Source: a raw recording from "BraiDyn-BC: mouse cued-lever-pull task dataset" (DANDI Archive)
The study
25 water-restricted, head-fixed mice were trained over 15 sessions to pull a lever with the right forelimb within 1 s of a tone and hold it for a water drop, during wide-field calcium imaging and behavioural recording.

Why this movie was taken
One of many task recordings collected to relate cortex-wide activity to movement and learning; not chosen for its content. Awake female VG1-GC#130 (VGluT1-Cre::Ai162, GCaMP6s in excitatory neurons), 202 days old, training day 8. Dorsal cortex through intact skull; olfactory bulbs top, visual cortex bottom, left hemisphere left. Left panel: blue-excited fluorescence, fixed contrast. Right: blue minus violet dF/F against each pixel's 25th percentile in this clip, -5.3% (black) to +39.2% (white); brighter = more active. It shows population activity, not single cells; some blood-flow signal remains on vessels. Nine raw frames are averaged per frame (about 0.3 s), 0-59.4 s; scale not recorded. 0.2 s tones at 3.9 s (pull too short) and 34.0, 38.6, 55.8 s (missed); no water given. Lever pulling: 0.0, 4.3-4.9, 7.1-10.4, 11.6, 15.1-16.4, 19.4-20.0, 21.2-21.9, 25.0-26.8, 29.8-30.2, 40.6-41.0, 43.8-44.1, 46.1, 49.4-49.8, 51.7-52.2, 58.6-58.8 s. Licks and body movement were also logged.

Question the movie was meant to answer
How, where and when does activity across dorsal cortex change, if at all, around tones, lever pulls, licking and body movement?

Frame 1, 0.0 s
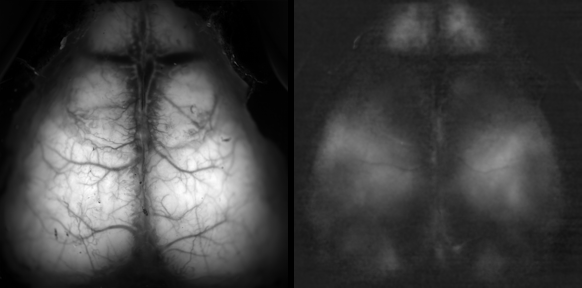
Excitatory neurons across both hemispheres of this mouse's dorsal cortex express GCaMP6s, so when a local population fires, calcium enters its cells and the dF/F there rises; each patch pools many cell bodies, dendrites and axons, and GCaMP6s decays slowly enough to blur events closer than about a second. Frontal motor areas normally plan and drive forelimb and tongue movements, the somatosensory areas behind and lateral to them receive touch and limb feedback, and retrosplenial and visual cortex lie further back. The experiment asks how these areas are recruited by tones, by pulls of the right forelimb, and by licking and body movement on the eighth training day.

The cortex is already moderately active as the clip opens on a logged pull. Both hemispheres show raised signal in a broad central-to-lateral territory, probably limb and trunk somatosensory cortex with adjoining motor cortex, while anterior frontal and midline retrosplenial cortex stay near baseline and posterior visual cortex shows only weak patches. The olfactory bulbs are active too, perhaps with sniffing. A right-limb command alone should favour the left hemisphere, yet the right is at least as active. No lick is logged and the load sensor reads about its session average, so posture, both forelimbs or arousal may contribute, but vigorous body movement is not recorded. What preceded this pull is unseen, so its cause remains open.

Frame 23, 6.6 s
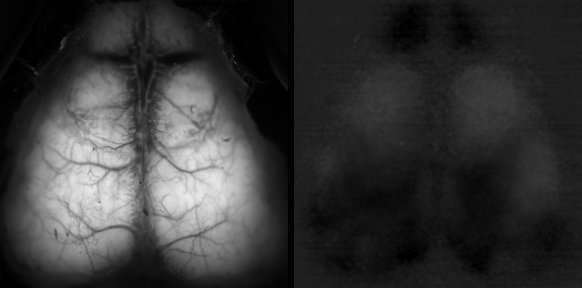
Cortical excitatory populations go through one brief global activation, then a weaker sequence around the short pull. At 0.6 s activity jumps from the central territory to nearly all dorsal cortex in both hemispheres; it peaks at 0.9 s, strongest along the lateral margins (about 32% left, 25% right), probably whisker or secondary somatosensory cortex, and has mostly collapsed by 1.8 s. No tone or lick precedes it and the load sensor reads about average, so whisking, arousal or spontaneous synchrony is likelier than vigorous body movement.

After the 3.9 s tone the cortex stays flat until 4.5 s, when the pull and its licks are under way, so the rise follows movement rather than the tone. Probable forelimb cortex leads and peaks at 4.8 s, slightly higher on the left, contralateral to the pulling limb (about 15% against 12%), while frontal cortex rises less. By 5.4 s frontal cortex is quiet, while posterior-medial somatosensory and visual areas are still raised, perhaps reflecting sensory feedback or postural adjustment.

At 6.6 s frontal cortex is weakly active again while posterior cortex and olfactory bulbs dip below their reference level, possibly with residual blood-flow signal. This precedes the 7.1 s pull, so it may be preparatory, but one instance cannot establish that.

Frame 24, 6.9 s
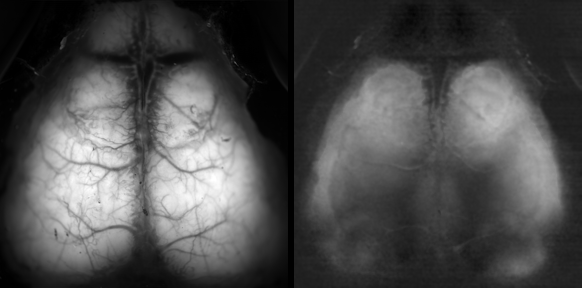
Excitatory populations in the frontal motor cortex of both hemispheres now fire strongly together, and the surge reaches the lateral somatosensory margins within one 0.3 s step. It builds on the weak frontal patches seen at 6.6 s, which fits a ramp into movement. The lever pull is logged at 7.1 s, however, and this averaged frame may reach its onset, so early movement and sensory feedback could already contribute. With no tone since 3.9 s, the pull is probably self-initiated.

Recruitment is selective: posterior-medial cortex between the lateral band and the midline stays low, retrosplenial cortex rises only slightly, and a posterolateral patch, probably visual cortex, brightens more on the right. The frontal response is again at least as strong on the right, ipsilateral to the pulling limb. That argues against a pure right-forelimb command. The load sensor averages 1.8 times its session mean over 6-8 s while no lick contact is logged, so whole-body movement or arousal probably adds drive, rather than licking. Thin bright lines along vessels are probably residual blood-flow signal.

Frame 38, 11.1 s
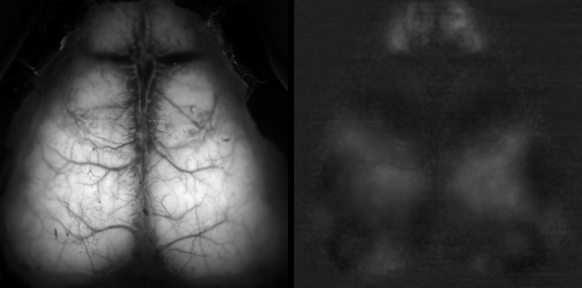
Excitatory activity moves from a brief frontal burst to a slower parietal response as the mouse makes a long pull (7.1-10.4 s). The frontal and lateral surge has nearly gone by 7.5 s, so the first burst marks the start of the pull and is not sustained through it. This drop is quick for GCaMP6s, so blood-flow signal may have exaggerated it. Frontal and lateral cortex rise again, to about 10-18% at 8.4-8.7 s, with the single lick contact at 8.4 s and the strongest early body movement (load 3.2 times average over 8-10 s).

Central somatosensory cortex, probably limb and trunk areas, builds on both sides, peaks at 8.7-9.0 s and fades to a weak remnant at 11.1 s, after release. Probable forelimb cortex is stronger on the right at the peak (26% against 19%), ipsilateral to the pulling limb, so posture or whole-body movement probably contributes alongside touch and proprioceptive feedback from the lever. Left posterior visual cortex is also raised.

The olfactory bulbs rise with this movement by 8.4 s and fall by 11.1 s, perhaps with sniffing. The bright midline at 8.4 s follows the sagittal sinus, so it is probably blood-related rather than retrosplenial firing.

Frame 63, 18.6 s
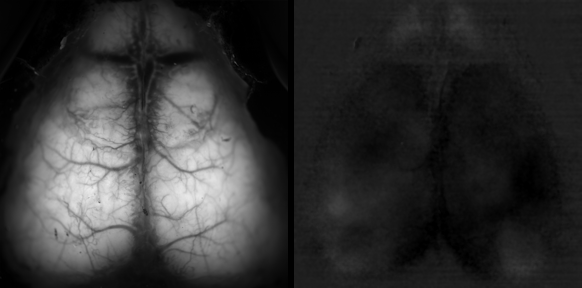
Excitatory populations pass through a quiet spell, then a front-to-parietal sequence around the 15.1-16.4 s pull. By 12.3 s, after the brief 11.6 s pull, somatosensory activity has faded and visual cortex is raised on both sides, from visual input or a change in arousal. The cortex is nearly silent at 13.5 s.

Frontal motor and retrosplenial cortex switch on together at 14.7 s, just before the first logged lick (15.0 s) and the pull, and are strongly active in both hemispheres at 15.0 s while parietal somatosensory areas stay low. Such a frontal lead recalls 6.9 s; retrosplenial recruitment is new, in broad bands beside the sinus, so neural activity is likelier than vessel signal alone. Medial frontal and retrosplenial activity then falls, but lateral frontal cortex keeps rising to about 22-24% at 15.6-15.9 s and stays high to 16.5 s, spanning the lick bout of 15.0-16.4 s. This lateral frontal activity therefore probably drives or reports licking, while forelimb and lateral somatosensory cortex join with limb and facial feedback. Its near symmetry suits tongue and face better than the right forelimb alone.

A weak parietal remnant persists at 17.4 s as the olfactory bulbs rise. By 18.6 s much of the cortex is below reference, darkest along the midline, probably partly from delayed blood flow.

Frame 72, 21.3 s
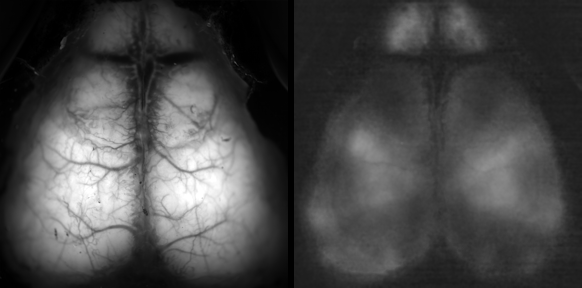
Excitatory populations go from near silence to a somatosensory-dominated response as the mouse makes two short pulls with no tone. The cortex is still quiet at 19.2 s and rises only faintly at 19.5 s, as the first pull begins, so this pull lacks the strong frontal lead of 6.9 and 15.0 s; that lead is not obligatory. By 19.8 s lateral frontal and somatosensory cortex are active on both sides, during licking at 19.5-20.1 s that can account for part of it (the bright sinus is probably blood-related), and activity grows in central limb and trunk areas by 20.4 s, after release. This fits limb, facial and postural feedback, blurred by GCaMP6s decay.

At 21.0 s the frontal and lateral activity has faded, while a compact left patch, probably forelimb sensorimotor cortex, stands out and brightens at 21.3 s during the second pull, which has no logged lick. Being contralateral to the pulling limb, it is the clearest candidate so far for a right-forelimb signal, though the right parietal response remains broader. The olfactory bulbs also rise sharply, perhaps with sniffing.

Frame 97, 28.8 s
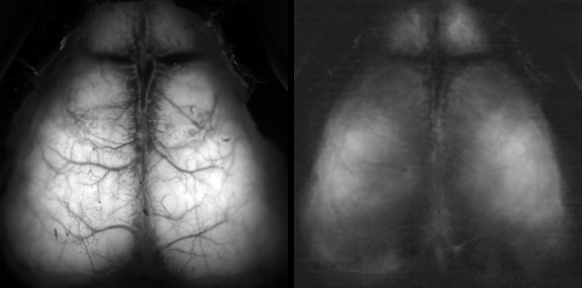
Excitatory populations finish the short pull with a left forelimb focus, switch off, then build a bilateral somatosensory response that outlasts the next pull. The left focus, contralateral to the pulling limb, peaks at 21.6-21.9 s (about 21% against 16% on the right) and keeps that advantage as it fades into broader central activity by 22.5 s. By 23.7 s the cortex is nearly silent, with lateral areas and olfactory bulbs below reference and only a small right visual patch active.

Retrosplenial and central limb and trunk areas rise at 24.3 s, about 0.7 s before the 25.0-26.8 s pull, so the early part cannot be feedback from the lever; preparation, posture or earlier body movement is likelier. Frontal cortex stays weak, and no compact left focus forms, although left somatosensory cortex becomes modestly stronger by 26.4 s.

The response strengthens from 26.7 s, as the lever is released, and reaches about 25% while spreading laterally by 27.6 s. By 28.8 s the medial part fades while lateral, probably forelimb and whisker, cortex stays high. The load sensor averages 3.3 times its session mean over 26-28 s and no lick is logged, so whole-body movement, perhaps with whisking, explains this late rise better than licking. Midline brightening along the sinus is probably blood-related.

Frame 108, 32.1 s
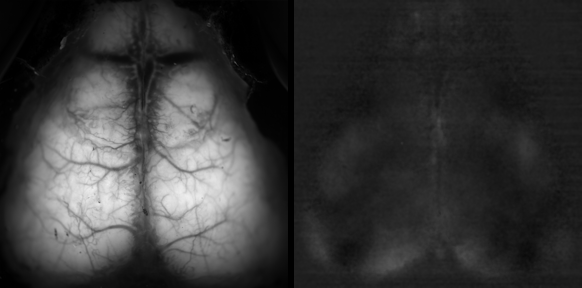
Excitatory activity adds a visual response to fading lateral somatosensory activity around the short 29.8-30.2 s pull, revives briefly in left sensorimotor cortex, then nearly switches off. The lateral response is already weakening at 29.4 s and does not surge at 30.0 s, during the pull, although body movement stays high (load 2.0-2.4 times average over 28-32 s). Frontal cortex is only weakly raised, and no distinct left forelimb focus appears during the pull, so the pull itself adds little signal.

Left visual cortex brightens by 30.0 s and both sides are raised by 30.6 s, after release, while frontal cortex goes quiet. Posterior activity also followed the pulls at 4.3 and 11.6 s, so it may reflect a post-movement change in arousal or visual input.

At 31.2-31.5 s left sensorimotor cortex strengthens again, to about 18% against 11% on the right, around and just after licks at 30.8-31.1 s and with no pull. A left focus here therefore need not mean lever pulling; unrecorded right-paw movement, facial movement or posture could also produce it.

By 32.1 s only faint lateral and posterior-medial remnants persist and the olfactory bulbs have faded, leaving a quiet cortex about 2 s before the next tone.

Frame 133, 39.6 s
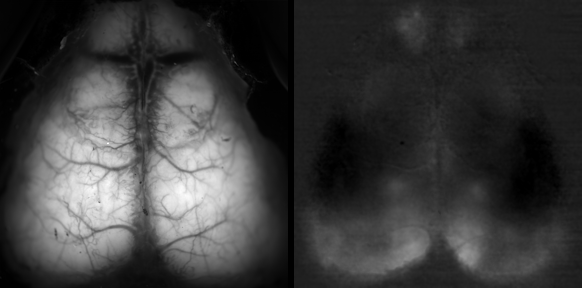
Excitatory populations in lateral frontal and somatosensory cortex are active on both sides in two phases without any lever pull, then fall quiet as visual cortex takes over. A modest bilateral band builds from 33.3 s, while the mouse licks (33.3-34.7 s), peaks at 33.9 s at about 9-12% and shrinks to mainly a right lateral patch by 34.5 s. Because it was rising before the missed 34.0 s tone, licking explains it at least as well as sound, and the tone evokes no separate widespread response.

A stronger surge starts by 35.4 s and peaks at about 20% at 35.7-36.0 s, when no lick is logged; it dips at 36.6 s and peaks again at 37.2 s, during licking at 36.6-37.5 s, and is mostly gone by 38.4 s. Body movement, raised to 1.5-1.9 times average, probably drives the first peak, with licking added in the second. Its resemblance to earlier pull-related activity supports the view that much of that pattern is not specific to the right forelimb.

Visual cortex is already raised at 38.4 s, before the second missed tone, so the tone did not start this rise. By 39.6 s it is stronger, with small symmetrical medial-parietal foci, while lateral somatosensory cortex sits about 4-5% below reference. This probably reflects movement returning to average, though delayed blood flow may deepen the dip.

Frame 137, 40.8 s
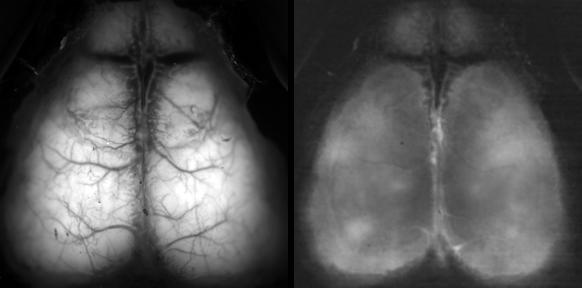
Cortical excitatory populations pass from near quiet, with two active medial-parietal foci, to a broad bilateral activation as the mouse makes the 40.6-41.0 s pull, too late to count for the 38.6 s tone. Visual cortex fades by 40.2 s. The lateral somatosensory dip largely recovers by 39.9 s, faster than blood flow usually changes, which weakens my suggestion that delayed flow deepened it.

The paired foci sharpen by 40.2 s, before the logged pull. They may be trunk or hindlimb somatosensory or parietal association cortex, perhaps reflecting a postural adjustment, but one instance cannot show preparation.

Signal rises almost everywhere at 40.5 s, around pull onset. By 40.8 s it is strongest in probable forelimb cortex on the right (about 22%) and in posterolateral visual cortex on both sides (about 20%), with lateral frontal cortex lower at 14%. The foci now barely stand out. There is neither a frontal lead nor a left forelimb focus; the forelimb response favours the right, ipsilateral to the pulling limb. The only lick contact comes afterwards, at 40.9 s, and the load sensor is near average, so arousal or posture is likelier than licking to have spread this activation. The sinus brightens too, so blood-related signal may inflate the widespread rise.

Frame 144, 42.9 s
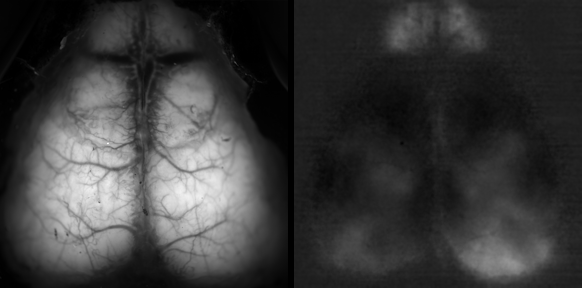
Excitatory populations reach their widespread peak just after the lever is released at 41.0 s, then shut down from front to back. At 41.1-41.4 s probable forelimb cortex is strongest, higher on the right (28% against 24%), but posterolateral visual cortex is almost as active, and the paired medial-parietal foci have grown into broader patches, probably hindlimb or trunk cortex. This fits limb and postural feedback, with licking at 40.9-41.1 s and GCaMP6s lag contributing. Sinus brightness also peaks at 41.1 s and soon fades, so blood signal may inflate that frame.

By 42.0 s frontal cortex is quiet while the parietal patches and visual cortex persist, so the decline is not just uniform indicator decay. Visual activity, equal on the two sides at 41.4 s, lasts longer on the right, where it alone stays clearly raised at 42.9 s (15% against 4%). Posterior activity again outlasts a pull, perhaps reflecting arousal or visual input.

The olfactory bulbs peak with the cortex at 41.4-41.7 s and then fade more slowly than frontal and lateral areas, possibly with sniffing. Frontal and lateral cortex are below reference at 42.9 s, with no sign of preparation 0.9 s before the next pull.

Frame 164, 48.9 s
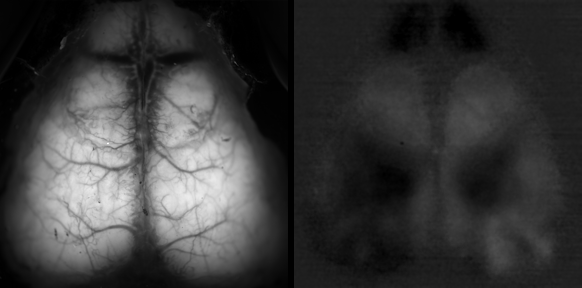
Excitatory populations answer two brief, tone-free pulls with modest bilateral responses, then pass twice through a weak frontal state before the next one. At 43.8 s, as the first pull begins, little is raised. By 44.1-44.4 s limb, trunk and visual areas on both sides reach about 10-11%, with only slight frontal activity, fitting feedback blurred by GCaMP6s. By 45.0 s just a faint right medial-parietal remnant persists, ipsilateral to the pulling limb and so probably postural.

After the 46.1 s pull, somatosensory cortex is again active on both sides at 46.5-46.8 s, with visual areas raised briefly and frontal cortex nearly quiet, which fits feedback or body movement. By 48.0 s this has reversed: medial frontal cortex is modestly raised and somatosensory cortex low. That frontal rise fades by 48.3 s, and a second appears at 48.9 s with weak retrosplenial bands while medial-parietal cortex and the olfactory bulbs lie below reference.

This resembles 6.6 and 15.0 s. Pull feedback cannot explain it, but the 48.0 s episode dies away over a second before the 49.4 s pull, so there is no continuous build-up. No lick is logged between 41.1 and 49.3 s and movement is average or less, so a still, alert state or a spontaneous fluctuation is as plausible as preparation.

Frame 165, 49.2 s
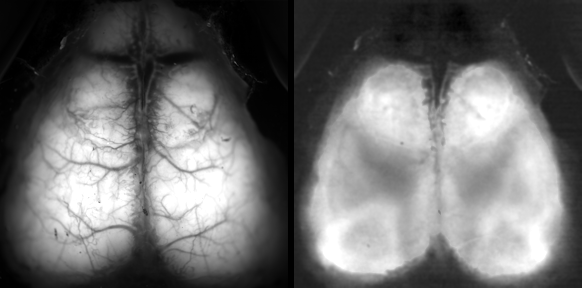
Excitatory populations across almost all of dorsal cortex fire together within one 0.3 s step, in the most widespread surge of the clip so far. It builds on the weak frontal and retrosplenial pattern at 48.9 s: frontal motor cortex becomes intensely active on both sides (about 32-36%) and retrosplenial bands rise, while medial-parietal somatosensory cortex rises least. Posterolateral cortex matches the frontal response, brightest around a dimmer centre, probably higher visual areas bordering primary visual cortex.

The frontal emphasis recalls 6.9 and 15.0 s and fits movement initiation, but this averaged frame probably includes the onset of both licking (49.3 s) and the pull (49.4 s), so their order cannot be resolved. Its near symmetry and visual recruitment with no tone suggest more than a right-forelimb command. The load sensor is below average over 48-50 s (0.7), so vigorous body movement is unlikely; arousal or spontaneous synchrony is more plausible. Some GCaMP6 transgenic lines show brief interictal-like events, typically bilateral and strongest in frontal and lateral cortex, though this line was not among those tested (PMC5604087). The olfactory bulbs stay low, arguing against a uniform lighting change, though midline vessel edges suggest some blood-related signal.

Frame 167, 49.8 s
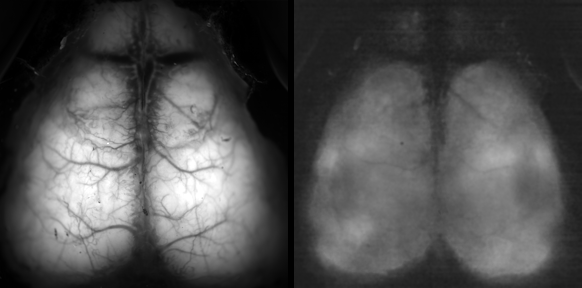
Excitatory populations end the cortex-wide surge almost as abruptly as it began, and activity settles into limb-related somatosensory cortex during the 49.4-49.8 s pull. By 49.5 s, just after pull onset, frontal motor and posterolateral visual cortex have lost about a third of their signal and the front-to-back contrast is nearly gone. Frontal signal then loses about a third again by 49.8 s, a half-time of about 0.4-0.5 s, close to the pace expected of GCaMP6s itself, so the firing behind the surge was probably one brief synchronous volley. Strong frontal firing again accompanies the start of a pull without lasting through it, as at 7.1 s.

By 49.8 s, central patches, probably forelimb or trunk cortex, hold their signal while their surroundings fade, fitting limb and postural feedback. They appear on both sides but are broader on the right, ipsilateral to the pulling limb, so right-forelimb feedback alone is insufficient. Small lateral foci, possibly facial cortex, flank them, consistent with the licks logged at 49.3-49.8 s, while an adjoining area, probably whisker cortex, is low on both sides. Visual patches persist on both sides, and the olfactory bulbs recover slightly.

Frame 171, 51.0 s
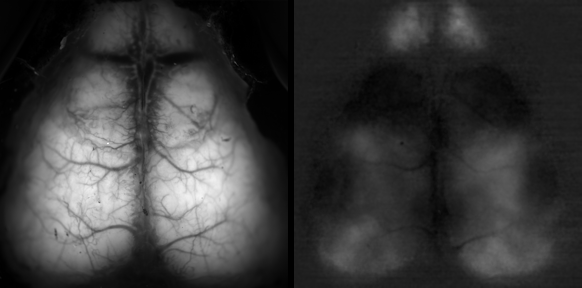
Excitatory populations shut down from front to back after the lever is released at 49.8 s, while limb-related somatosensory cortex briefly outlasts the rest. By 50.1 s a compact left patch, probably forelimb cortex, has sharpened to about 23%, above the matching right area (19%), and keeps that lead at 50.4 s as frontal cortex falls quiet. The left focus is contralateral to the pulling limb, so it may carry forelimb feedback, delayed by GCaMP6s. The right response is broader and reaches further back and toward the midline, suggesting trunk or hindlimb involvement and a postural adjustment.

Both patches fade by 50.7 s, and at 51.0 s visual cortex on both sides and a right parietal remnant persist. Frontal and lateral cortex are below reference, perhaps from reduced firing after the 49.2 s surge, deepened by delayed blood flow. The olfactory bulbs rise steadily as the cortex falls, reaching about 11% at 50.7 s, possibly with sniffing. No frontal build-up is visible 0.7 s before the next pull, so the early rise at 48.0 s is not a consistent preparatory signal.

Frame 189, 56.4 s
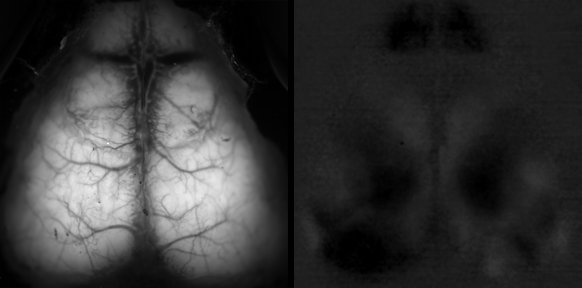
Excitatory populations go from a visual-dominated response, through near silence, to a brief midline network state without a pull. At 51.9 s, during the 51.7-52.2 s pull, right visual and adjoining parietal cortex brighten while frontal cortex stays low. The visual rise was already present at 51.0 s, so it need not be caused by this pull. A weak left forelimb patch follows at 52.2-52.5 s (about 9% against 6%), contralateral to the pulling limb. Activity weakens by 52.8 s, and at 53.7 s the cortex is nearly quiet. The olfactory bulbs fall below reference over that step, possibly from changed sniffing or blood flow.

At 54.3 s medial frontal and retrosplenial cortex jump together on both sides to about 15%, with weaker lateral, probably whisker, areas, while medial-parietal cortex stays low. They have halved by 54.6 s and gone by 54.9 s. This comes 1.5 s before the tone and over 4 s before the next pull, with no lick logged and below-average movement. It weakens a preparatory reading of the similar 48.9 s pattern and favours a spontaneous or arousal-linked network state; in other mice, ongoing bilateral fluctuations are also strongest near the midline (PMC6510533).

Through 56.4 s, after the missed 55.8 s tone, only a faint midline pattern and right lateral patch appear, so no strong tone response is visible.

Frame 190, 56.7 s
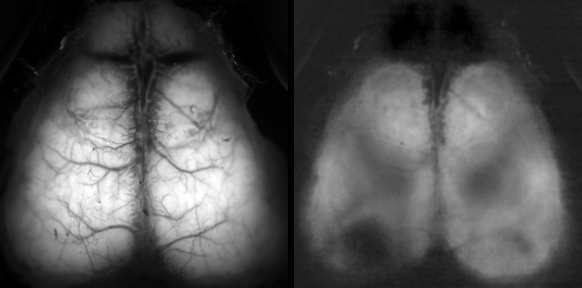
Excitatory populations across nearly all of dorsal cortex fire together within one 0.3 s step, repeating the 49.2 s surge at about half the size and in the absence of any lever pull. Medial frontal motor cortex rises most on both sides (about 23%), with strong retrosplenial and lateral, probably whisker or auditory, recruitment. Medial-parietal and left visual cortex remain the weakest areas, but they also rise from below reference, so their relative darkness partly carries over the earlier pattern.

The surge comes about 0.9 s after the missed tone, too late for a direct auditory response, and 1.9 s before the next pull. No lick is logged from 49.8 to 58.8 s and the load sensor is well below average over 56-58 s (0.6), so licking or vigorous body movement is unlikely; a whisker twitch or delayed arousal response remains possible. Spontaneous or interictal-like synchrony is plausible, given its abrupt, bilateral form. In a later session this same mouse shows several comparable surges without pulls or licks. This weakens my reading of the 49.2 s surge as movement initiation. The olfactory bulbs stay low, again arguing against a lighting change, though vessel edges suggest some blood-related signal.

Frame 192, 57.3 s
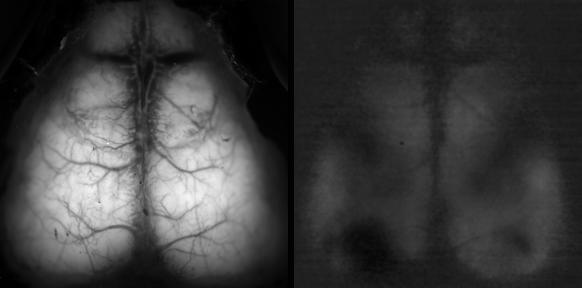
Excitatory populations hold the cortex-wide surge for roughly 0.3-0.6 s and then lose nearly all of it, with no lever pull. At 57.0 s frontal cortex has dimmed only slightly and lateral and visual areas remain high. By 57.3 s only medial frontal cortex, lateral bands, probably whisker or auditory cortex, and right visual cortex stay modestly raised at about 4-7%, while left visual cortex is back below reference.

No limb somatosensory response follows, unlike the central patches after the 49.2 s surge. Those patches therefore probably reflected the pull, while the surge itself can occur without one. With no lick and little body movement logged, this favours spontaneous or interictal-like synchrony or a brief arousal burst.

The final drop, about two-thirds or more of the frontal signal in one 0.3 s step, outpaces typical GCaMP6s decay and the fall after 49.2 s. A brief volley alone cannot explain that, so delayed blood flow probably adds to it. The olfactory bulbs return to near reference as the cortex falls, from altered sniffing or the same artefact.

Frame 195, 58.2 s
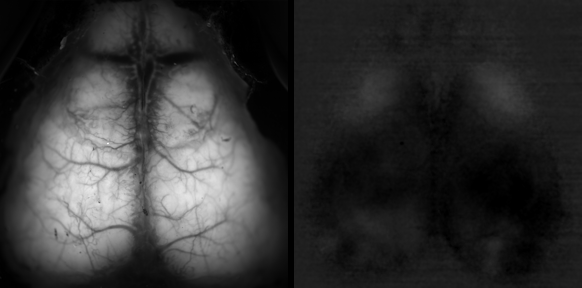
Excitatory populations drop into a deep quiet after the surge, and then lateral frontal motor cortex on both sides switches on alone, shortly before the 58.6 s pull. By 57.6 s the lateral bands have gone and somatosensory cortex is below reference, with only weak posterior signal left. The dip deepens by 57.9 s, most on the right. Compared with the level just before the surge, the fall is largest in medial frontal and right whisker cortex, which surged strongly, and small in central parietal cortex, which surged less, so reduced firing or delayed blood flow following the surge is a reasonable explanation. Lateral frontal cortex, which surged yet dips little, does not fit a simple scaling. Movement was already low before the surge, so its loss cannot explain much.

At 58.2 s paired frontal patches emerge, slightly stronger on the right, while medial frontal and retrosplenial cortex stay low, unlike at 54.3 s. They probably include anterior lateral motor cortex, which in other mouse studies supports planning of licking (PMC10620095), and perhaps rostral forelimb cortex. They arise about 0.4 s before the pull and 0.6 s before a logged lick, so both could be in preparation, and feedback from either is unlikely.

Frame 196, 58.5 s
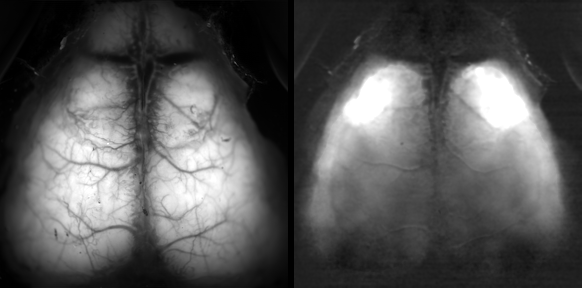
Excitatory neurons in the lateral frontal motor cortex of both hemispheres go from weakly active to an intense, focal burst that reaches the display ceiling (at least 39%) within one 0.3 s step. The burst grows from the same paired patches that switched on at 58.2 s, still slightly larger on the right, so they look like an early stage of this event. Lateral margins, probably facial and whisker somatosensory cortex, rise moderately. Medial-parietal and retrosplenial cortex rise less, and the most posterior visual cortex stays near reference.

A frontal lead into the 58.6 s pull recalls 6.9 and 15.0 s and fits movement initiation, though this averaged frame probably includes pull onset. A lick contact is logged at 58.8 s, so the tongue is probably being driven as well, which suits the bilateral pattern with no left dominance and the emphasis on lateral frontal cortex, as during the 15.0-16.4 s lick bout. An interictal-like burst is also possible, but this one is more focal than the 49.2 and 56.7 s surges and is tied to movement. The olfactory bulbs stay low, arguing against a lighting change.

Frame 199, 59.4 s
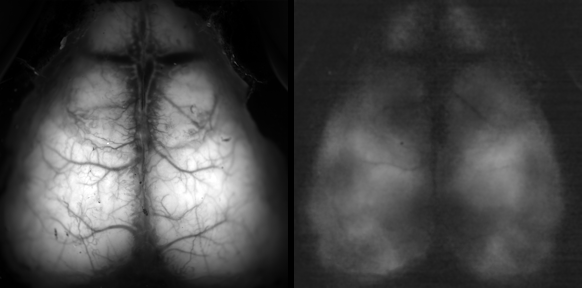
Excitatory activity passes from frontal motor to limb-related somatosensory cortex as the mouse completes the 58.6-58.8 s pull and makes a logged lick at 58.8 s. Lateral frontal signal is well below its peak by 58.8 s (about 28%), 15% at 59.1 s and only 7% by 59.4 s, so strong frontal firing again marks the start of a pull without lasting beyond it.

Central patches, probably forelimb, trunk and hindlimb cortex, stand out on both sides at 59.1 s and persist at 59.4 s, near 15%, while frontal signal fades, so they are not just a remnant of the burst. No such patches followed the pull-free surge at 56.7 s, which supports linking them to limb and postural feedback. They are nearly equal on the two sides, rather than favouring the side contralateral to the pulling limb, so posture, both forelimbs or facial feedback probably contribute.

Visual cortex rises on both sides by 59.4 s, another late posterior response, perhaps from arousal or visual input. The olfactory bulbs brighten slightly as frontal cortex quiets, possibly with sniffing.

